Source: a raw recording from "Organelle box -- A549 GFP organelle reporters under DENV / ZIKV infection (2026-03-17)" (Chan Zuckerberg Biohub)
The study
Live A549 human lung adenocarcinoma cells, each well carrying one GFP-tagged organelle marker, were imaged in 3D every 6 h on a spinning-disk confocal in two uninfected wells, one dengue well and one Zika well. The collection allows one marker to be compared across conditions; this field was not chosen for what it shows and may be uneventful.

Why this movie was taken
It is one of 8 NPM1 fields from the Zika well (D1); fields of a well may overlap and are not independent replicates. Left: GFP-tagged NPM1, a nucleolus marker, as a maximum projection that may not span the cells' whole depth, shown at gamma 0.7 with fixed contrast; the brightest parts can saturate. Right: label-free phase of the same field, one plane, reconstructed from brightfield. Five frames, at 0, 6, 12, 18 and 24 h after the first; filming began a few hours after virus was added, dose not given. Scale 0.353 µm per pixel. No channel reports which cells are infected. Cells can move, divide or detach unseen between frames. Bleaching, drift and focus are uncorrected.

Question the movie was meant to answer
Over 24 h in the Zika well, do the NPM1-GFP signal, the nuclei or the cells' appearance in phase change, and if so how and when, compared with uninfected and dengue wells?

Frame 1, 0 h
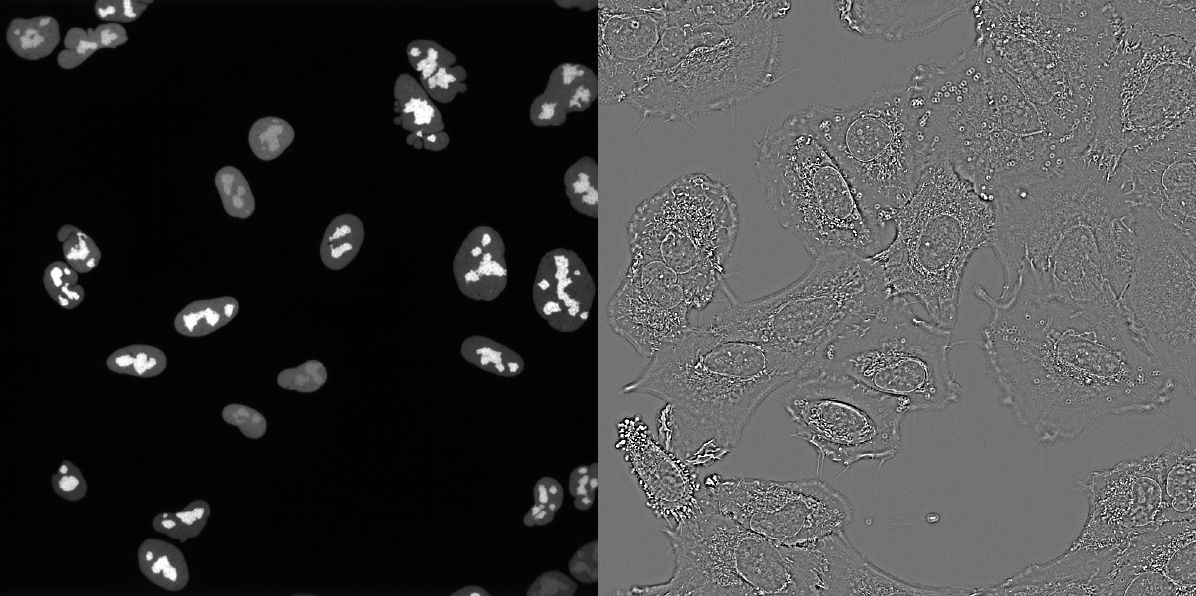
NPM1 builds the outer, granular component of the nucleolus, where ribosomal subunits mature. It normally exchanges between this condensate and the nucleoplasm, concentrating inside through weak interactions with RNA and proteins, so its distribution reports on ribosome production and nucleolar stress. Zika virus replicates on ER membranes in the cytoplasm, so the experiment asks whether infection eventually reaches the nucleolus, the nucleus or whole-cell form.

Most nuclei now hold NPM1 in large, irregular, lobed nucleoli over a weak nucleoplasmic pool, as expected of cells actively making ribosomes. Small dim pores within them are probably the fibrillar centres, where rRNA is transcribed and NPM1 is sparse. A minority differ: their nucleoli barely stand out, while their nucleoplasm looks as bright as or brighter than their neighbours'. Low expression alone would dim both pools, so NPM1 may be less well retained in those nucleoli, through stress, cell state or clonal variation.

Several nuclei are lobed or carry buds and micronucleus-like bodies, which chromosomally unstable A549 cells can show without virus. Most cells remain flat and spread with granular cytoplasm; one has a rough, blebbed margin, and a few contain rounded vesicles. Infection cannot be assigned to any cell, and virus was already present, so this is not an uninfected baseline.

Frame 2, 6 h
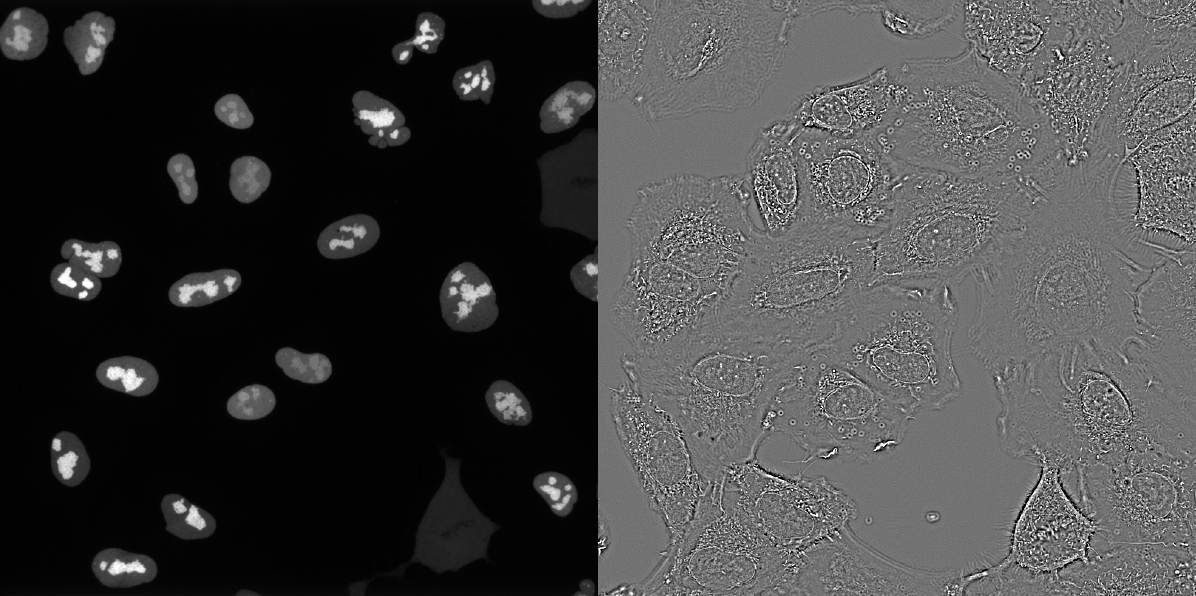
Two cells have entered mitosis and look to be in metaphase, the main change so far. In each, NPM1 now fills the whole cell body weakly, with no bright nucleolus or nuclear outline, except for a narrow central bar that excludes it. That bar has the shape and place of aligned chromosomes seen edge-on. In dividing cells generally, rRNA synthesis stops, the nucleolus disassembles and envelope breakdown frees NPM1 into the cytoplasm, part of it coating the chromosomes [PMC4032110]. Both cells have compact, contrasty bodies with retraction fibres or a tapering tail, so they have rounded only partly. Chromosomes are not labelled, but NPM1 leaking from a dying cell would not explain the bar.

Elsewhere nucleoli stay large and lobed, with no general NPM1 release. The weakly contrasted nuclei persist. Near the field's upper centre, two such nuclei have become three; the two smaller ones, each about two-thirds the area of the third, may be daughters of an unseen division. If so, the pattern is inherited, favouring a stable expression or clonal state over progressive stress.

The blebbed cell has smoothed and spread and its nucleus enlarged, so its earlier roughness was reversible, perhaps post-mitotic. The large budded nucleus keeps its buds. Nothing here points specifically to Zika.

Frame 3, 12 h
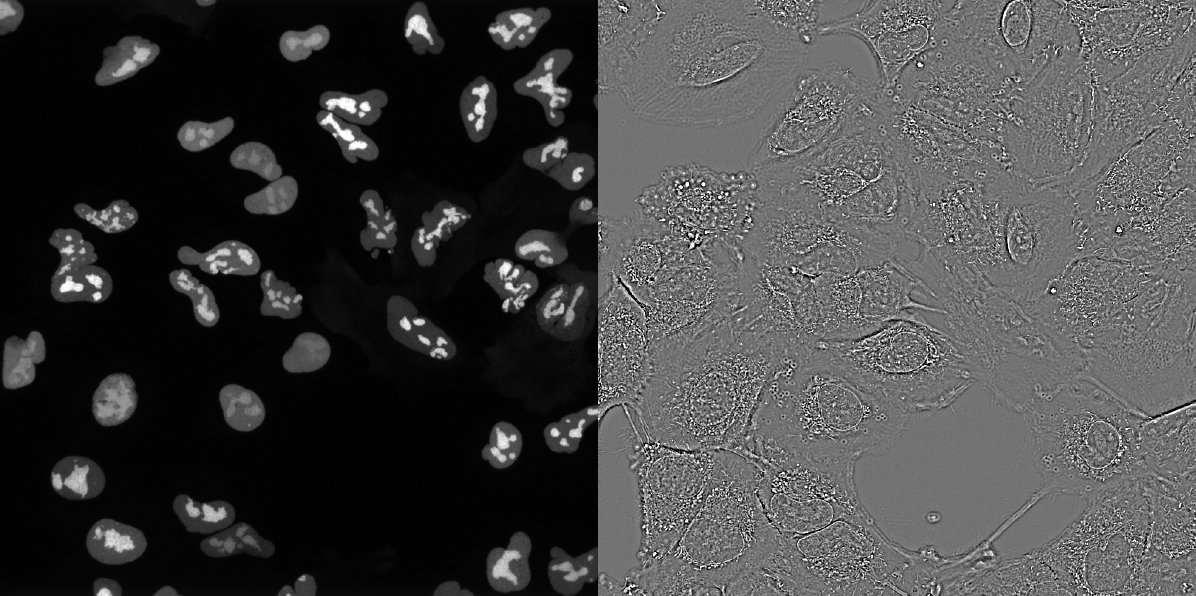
Many cells have probably divided or crowded in: the field holds roughly a dozen more nuclei, often in close pairs, and neither metaphase cell still shows strong whole-cell NPM1. That fits completed mitosis, although no daughters can be traced. Several cells on the right, where both metaphase cells lay, keep very faint cytoplasmic NPM1, roughly a quarter of the mitotic level or less. It is probably a residue not yet re-imported after division, though envelope leakage remains possible.

The striking change is in nuclear shape. Many nuclei are now kidney-shaped, lobed or deeply furrowed, and several hold NPM1 in small, scattered pieces. Nuclei and nucleoli re-forming after mitosis could explain this, as could mechanical folding. In other infected cells, Zika gathers ER into a compartment beside the nucleus, surrounded by a microtubule cage [PMC13517270]; that might press on nuclei, but nothing here shows it.

NPM1 still concentrates in most nucleoli. One weakly contrasted nucleus is now almost uniform, in a raised, contrasty cell, and a left-hand nucleus whose nucleoli probably stood out at 6 h now looks mottled. Dissolving nucleoli and condensing chromatin in prophase could give both patterns; a stress-related loss of retention is the alternative. Neither yet overturns the inherited-state reading.

One cell is crowded with rounded vesicles, probably stressed, but infection remains unassigned.

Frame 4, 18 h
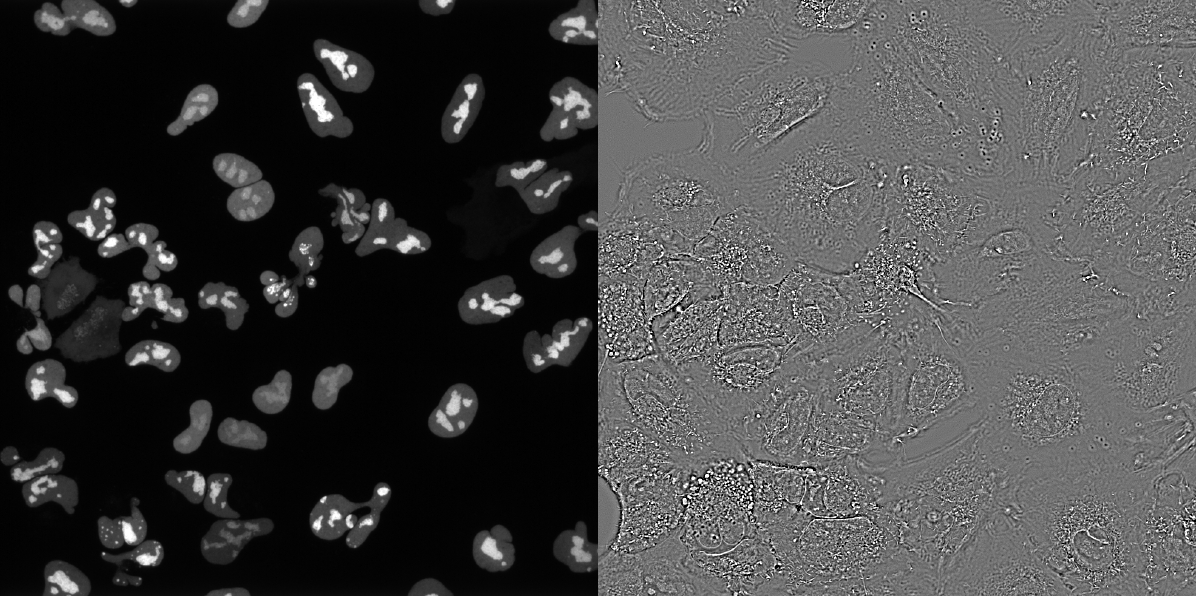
Nuclear distortion has deepened in part of the field, while most nucleoli keep their NPM1. On the left, several nuclei are now multilobed or horseshoe-shaped, yet hold bright nucleoli; most on the right are less distorted, some still oval. Perinuclear Zika membranes could press on them, as could crowding or faulty mitosis.

Near the centre, a nucleus is split into lobes and micronucleus-like bodies with NPM1 in bright specks, beneath a contracted cell. Another broken-up nucleus lies in or under a vesicle-packed cell. These are probably dying or mitotically damaged; Zika can cause ER-derived vacuolation [PMC6971992], but infection is unproven.

Two adjacent left-hand cells hold weak whole-cell NPM1 with fine central specks, probably sisters leaving mitosis, the specks being prenucleolar bodies. Their flat form leaves envelope leakage possible. On the right, a furrowed pair of nuclei, probably the pair seen there at 12 h, still lies in very faintly NPM1-filled cytoplasm. If they are the same, re-import there has been slow, or the envelope leaks slightly.

Two weakly contrasted central nuclei have apparently become four, all still weak. That fits the near-uniform nucleus having been in or near prophase at 12 h, and supports the inherited-state reading. Spreading cells have largely closed the lower gap.

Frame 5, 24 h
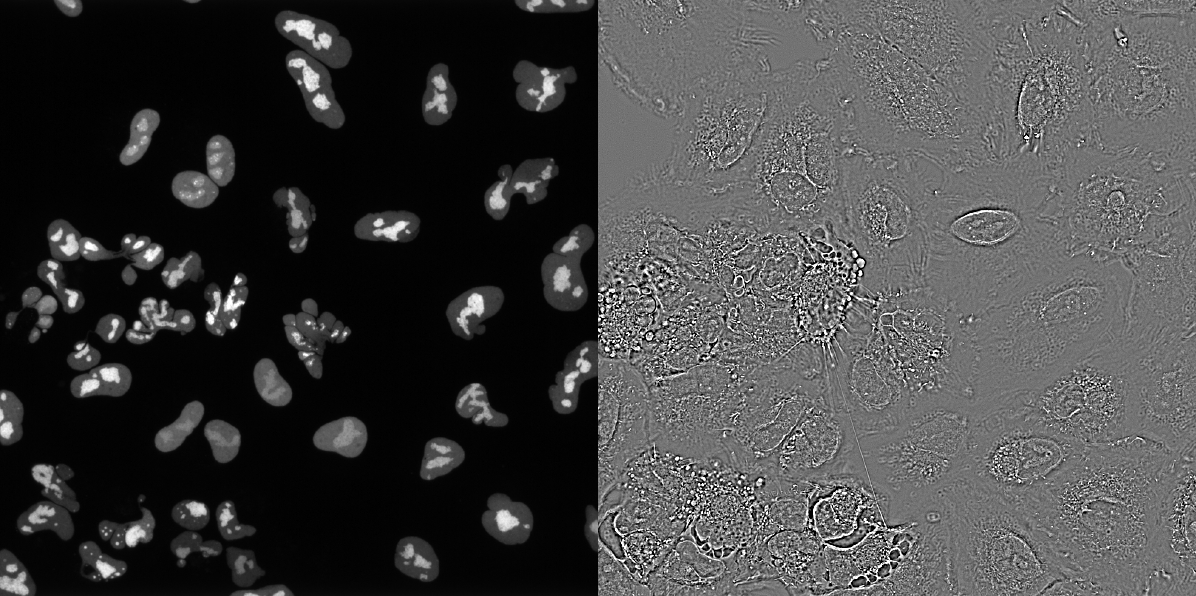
Part of the population is now strongly disturbed, but nucleoli still hold NPM1. On the left, nuclei have become more segmented: one has lobes strung on thin NPM1-containing strands. Two nuclei could be the broken-up central one from 18 h. One is a rosette of about ten lobes with NPM1 specks, in a granular cell that is still spread. The other, a short way to its left, is lobed and specked, inside a cell contracted onto retraction fibres with large marginal vesicles. The first would mean the cell had survived and respread; the second, that contraction and vesicle formation had continued. The fate I suggested at 18 h, death, is neither confirmed nor excluded.

The two cells with whole-cell NPM1 no longer show it; compact nuclei with distinct nucleoli lie nearby, two joined by a thread. That favours mitotic exit over permanent leakage, and the thread may be an unresolved chromatin bridge. The faint cytoplasmic NPM1 on the right has also gone, so any leak there did not last.

Vesicle-packed cells now form two left-hand groups. Local Zika spread could explain this clustering, as could related stressed cells or crowding. Most right-hand cells stay flat, though a few nuclei are furrowed. The four weak central nuclei remain weak, supporting a stable state. Furrowed nuclei also occur in uninfected wells at this hour, but fewer; with infection unmarked, no single cell here can be assigned to Zika.

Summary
NPM1 exchanges between nucleoplasm and nucleolus, concentrating where ribosomal subunits mature. Zika replicates on ER membranes outside the nucleus, so nuclear effects would probably be indirect.

At 0 h most cells were flat, with oval nuclei and large, lobed nucleoli, though a few nuclei were already budded. At 6 h two cells held weak whole-cell NPM1 around a bar that excluded it, probably metaphase chromosomes. By 12 h nuclei were more numerous, many furrowed or kidney-shaped, some with scattered NPM1, and one cell was packed with vesicles. At 18 h segmented nuclei gathered on the left, and two adjacent cells, probably sisters leaving mitosis, held diffuse NPM1 with fine specks. By 24 h lobed nuclei and vesicle-packed cells shared two left-hand areas, while most right-hand cells stayed spread with less distorted nuclei.

Nucleoli kept NPM1 in most cells throughout, so nuclear shape and cytoplasm changed more than NPM1 retention. Proliferation continued, although no division was followed and some cells may have migrated in.

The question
Partly answered. Nuclear shape changed from 12 h and became strongly abnormal in a subset by 18–24 h: about 5–10% of whole nuclei had a clearly indented outline at 6 h and roughly half or more at 18–24 h (touching nuclei count as one). Phase showed one vesicle-packed cell at 12 h, more at 18 h and two groups at 24 h. NPM1 changed less: some nucleoli became smaller and scattered, following the deformed nuclei. Whole-cell NPM1 at 6 and 18 h was no longer evident in the next frame, as mitosis predicts. Very faint cytoplasmic NPM1 around some right-hand nuclei at 12 and 18 h had gone by 24 h.

Compared with sample fields, nuclear shape is a difference of degree. At 24 h indented nuclei made up about 47–58% here and 39–47% in a second Zika field, against 33–38% in one dengue field and 21–34% in three uninfected fields, two of them well filled with cells. Deformation rose with time in uninfected cells too, so part of it is not viral; crowding alone does not obviously explain the excess. Large vacuoles recurred in the second Zika field, and no comparable groups stood out in the uninfected fields. Nucleolar NPM1 contrast overlapped among conditions, and metaphase-like release and weakly contrasted nuclei also occurred uninfected. These are few fields, one well per virus, with infection unmarked and virus present before the first frame, so a Zika contribution is plausible but unproven.

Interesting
1. Segmented nuclei and vesicle-packed cytoplasm occur in the same areas at 24 h. Zika can cause ER-derived vacuoles [PMC6971992], and in A549 cells its replication vesicles surround the nucleus at first, then cluster on one side [PMC13288479]; pressure from such membranes could deform nuclei, but crowding or faulty mitosis could too. The spatial association is fairly clear, its cause uncertain. Stain for Zika envelope protein or dsRNA, ER and lamin, and score single cells against matched-density uninfected wells.

2. The weakly contrasted nuclei went from two to three in the upper group by 6 h, and from two to four in the lower group by 18 h, all staying weak: their nucleoli were only about 1.4–2.2 times brighter than nucleoplasm, against five or more in typical neighbours. This suggests an inherited clonal state with poorer NPM1 retention or a different tag level; moderately sure. Similar nuclei in uninfected wells show that it does not need virus. Track lineages every 10 minutes, photobleach nucleoli, and measure tagged and total NPM1 and rRNA synthesis.

3. One central nucleus broke into lobes and specks by 18 h. At 24 h its successor could be a many-lobed rosette in a still-spread cell, or a specked nucleus in a contracted, vesicle-rich cell beside it. The first would be damage survived, the second progressing injury; low confidence. Image chromatin and lamin in 3D at short intervals, with a caspase reporter.

